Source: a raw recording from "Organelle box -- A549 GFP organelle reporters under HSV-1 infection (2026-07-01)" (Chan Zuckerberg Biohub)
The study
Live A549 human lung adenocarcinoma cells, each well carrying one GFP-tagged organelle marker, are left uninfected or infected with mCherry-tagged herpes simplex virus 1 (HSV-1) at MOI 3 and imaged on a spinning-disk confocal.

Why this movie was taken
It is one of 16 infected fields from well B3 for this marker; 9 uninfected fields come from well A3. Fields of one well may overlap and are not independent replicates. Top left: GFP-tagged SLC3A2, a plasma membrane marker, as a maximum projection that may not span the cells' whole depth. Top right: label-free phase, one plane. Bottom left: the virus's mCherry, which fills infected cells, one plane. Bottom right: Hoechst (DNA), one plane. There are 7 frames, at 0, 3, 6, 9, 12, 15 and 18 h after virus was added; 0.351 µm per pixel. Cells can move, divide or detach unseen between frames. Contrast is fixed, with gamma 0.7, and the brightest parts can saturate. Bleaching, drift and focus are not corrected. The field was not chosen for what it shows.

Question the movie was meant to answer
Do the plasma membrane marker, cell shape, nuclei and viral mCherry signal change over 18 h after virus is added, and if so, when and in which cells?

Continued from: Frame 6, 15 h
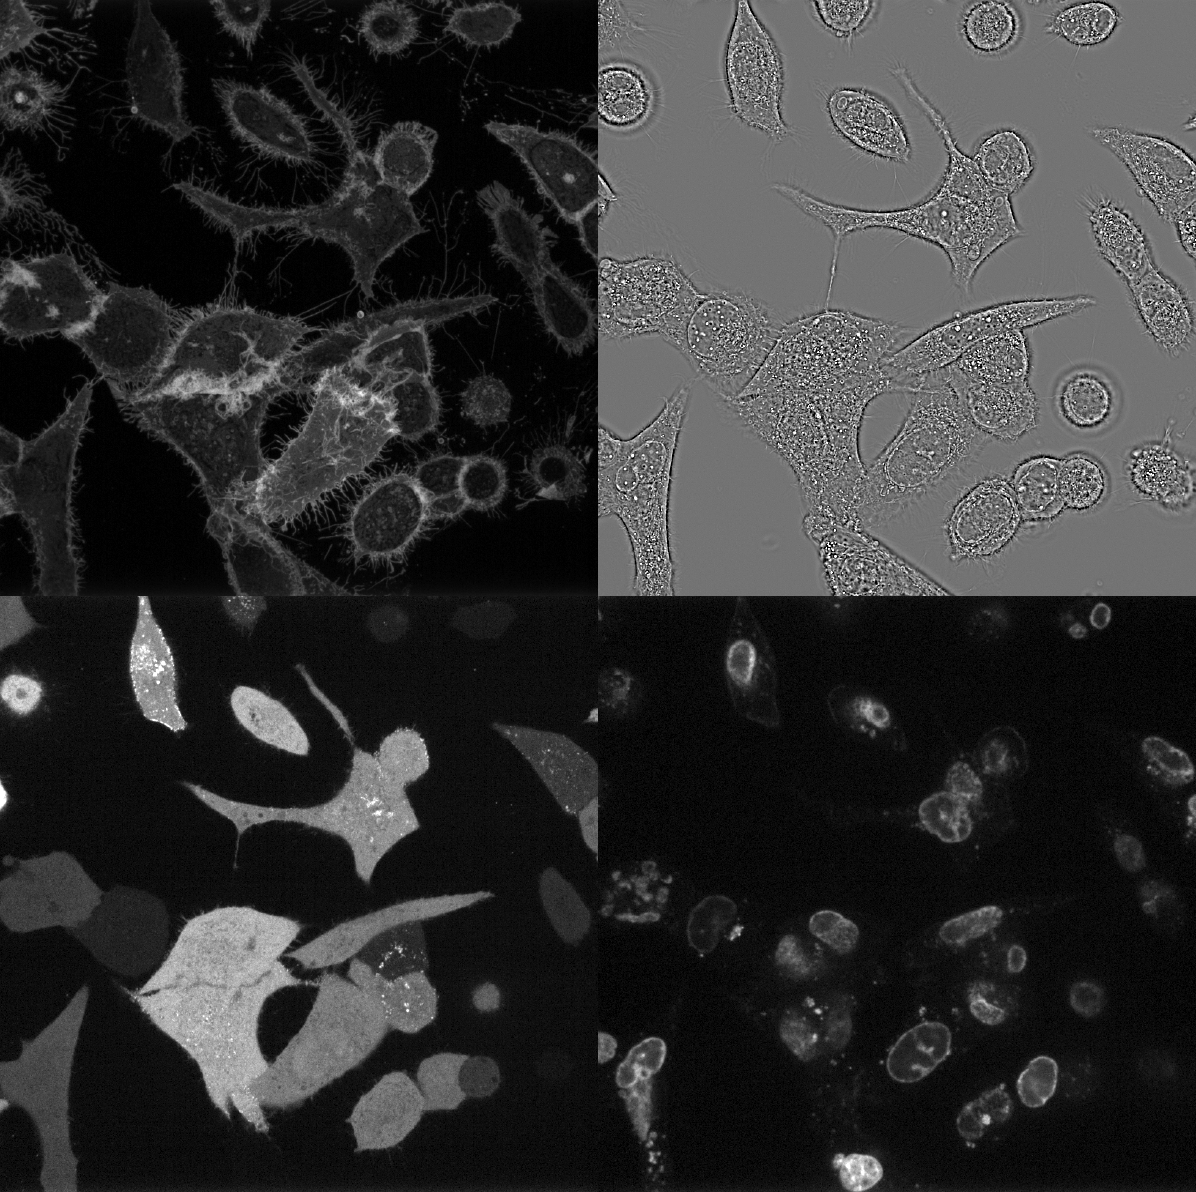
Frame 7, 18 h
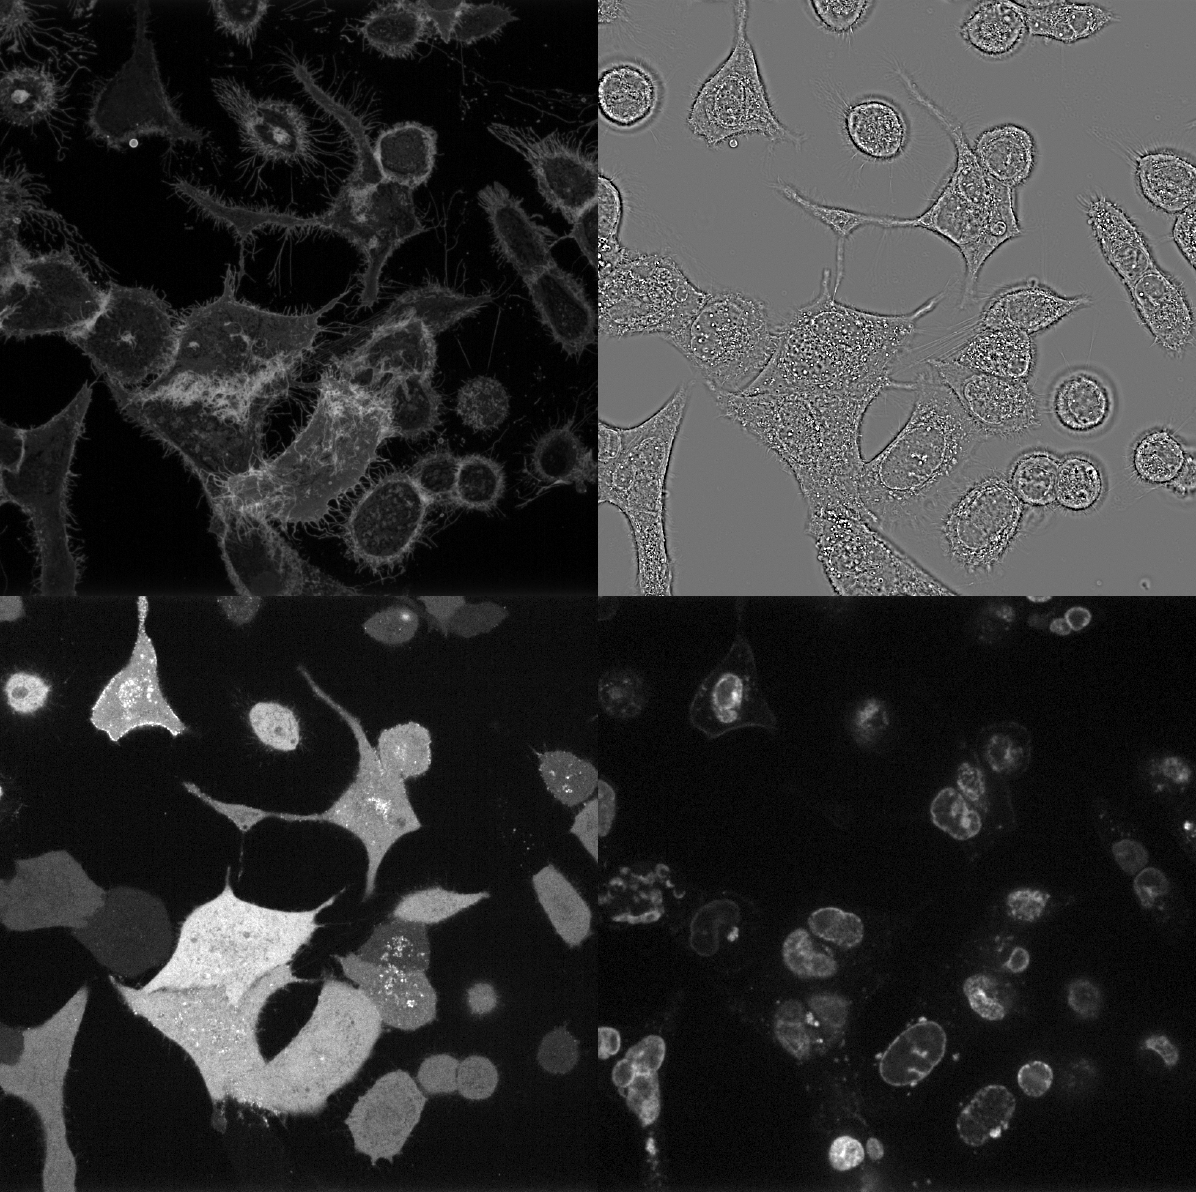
Fusion continues to reshape the island late in infection. The lower large cell and the SLC3A2-rich cell, distinct in mCherry at 15 h, now share continuous, nearly even signal with no seam. The SLC3A2-rich side has jumped by about half while the lower cell's rise has almost stalled, as expected if their cytoplasms mixed; the upper island cell, still separate, rose by about 40% over the same hours. Their nuclei remain apart, so any gathering has yet to happen. As the lower cell already held two nuclei, this adds a third. The upper island cell is now brighter than this syncytium across a sharp boundary, so the two remain separate cytoplasms.

Viral protein still rises in late starters, including cells beyond the island, while others remain dim or dark. The ragged, nearly dark cell of 15 h appears to have rounded up and become positive, which argues against it having died. Puncta remain abundant in the adjoining punctate pair and still cluster beside the elongated syncytium's nuclei, consistent with continuing assembly or trafficking.

The oval cell has rounded further and the elongated island cell has shortened, leaving retraction fibres, but the spindle has spread into a triangle. SLC3A2 remains at surfaces, with bright central patches in some rounded cells, either internal pools or projected surface folds.

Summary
HSV-1 delivers its genome to the nucleus and expresses its genes, then remodels chromatin, cytoskeleton and membranes; these steps are known from other work. In this movie, the cells showed no mCherry at 0 or 3 h. Positive cells covered about 4% of the cell area at 6 h, 38% at 9 h and 85% by 18 h, though some cells remained dim. The spread island loosened mainly from 6 h, as cells contracted and left SLC3A2-lined retraction fibres; covered area fell from 72 to 50%. Some cells later re-spread. One positive nucleus had a Hoechst-poor patch at 6 h, and from 9 h several had Hoechst-poor interiors inside bright rims, consistent with replication compartments displacing host chromatin. Fusion appeared by 9 h, in an elongated pair whose nuclei had gathered by 12 h and in the lower island cell, which then held two nuclei; the upper island cell also held two. A pair at the field's edge apparently fused by 12 h, and the lower island cell joined the SLC3A2-rich cell by 18 h. The upper and lower island cells stayed separate. Perinuclear puncta suggest assembly or trafficking, but do not prove virion production.

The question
Yes for all four, though cause is clearest at the level of the well. Viral mCherry rose asynchronously between 3 and 18 h. Cell shape changed: by 6 h many cells had contracted, including mCherry-dark ones, and fusion appeared at 9, 12 and 18 h. Three uninfected fields did the opposite, spreading from 54–76% to 84–100% cover without mCherry, while two other infected fields also shrank. Nuclei changed in one positive cell at 6 h and several from 9 h; matching rims were not seen in the uninfected fields. SLC3A2 stayed at surfaces, fibres and contacts, but its signal over the cells fell by about half, with the steepest drop between 3 and 6 h, while uninfected fields held steady; this argues against bleaching. Host shutoff could contribute: in other infected cells many host proteins fall, most late in infection (PMC7539533). Projection depth may also contribute. The fields come from one infected and one uninfected well, so replication is limited, and individual dark cells cannot be called uninfected.

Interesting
1. In the syncytium at 18 h, mCherry is nearly even, but the former SLC3A2-rich cell still carries roughly two to three times more SLC3A2 signal than the lower cell. Cytoplasm may mix faster than this membrane protein, through slow diffusion or tethering. Confidence is high for the difference, low for the cause. Minute-scale imaging with FRAP, or photoconvertible SLC3A2, would test it.

2. Contraction and SLC3A2 loss in some cells preceded detectable mCherry. Early infection or something in the inoculum could weaken adhesion; imaging stress alone is unlikely, as uninfected fields kept spreading. Confidence is high for the order, low for the cause. Compare mock, UV-inactivated and live virus, with ICP4 staining and adhesion markers.

3. Neighbouring cells differed by many hours in reporter onset: the SLC3A2-rich cell became positive only by 12 h, and a rounded island cell was still dim at 18 h beside bright neighbours. Unequal virus dose, a restrictive cell state or later spread could explain this. Confidence is high for the spread in timing, low for the cause. Counting incoming genomes per cell and adding neutralising antibody or a fusion blocker after entry would help separate these.

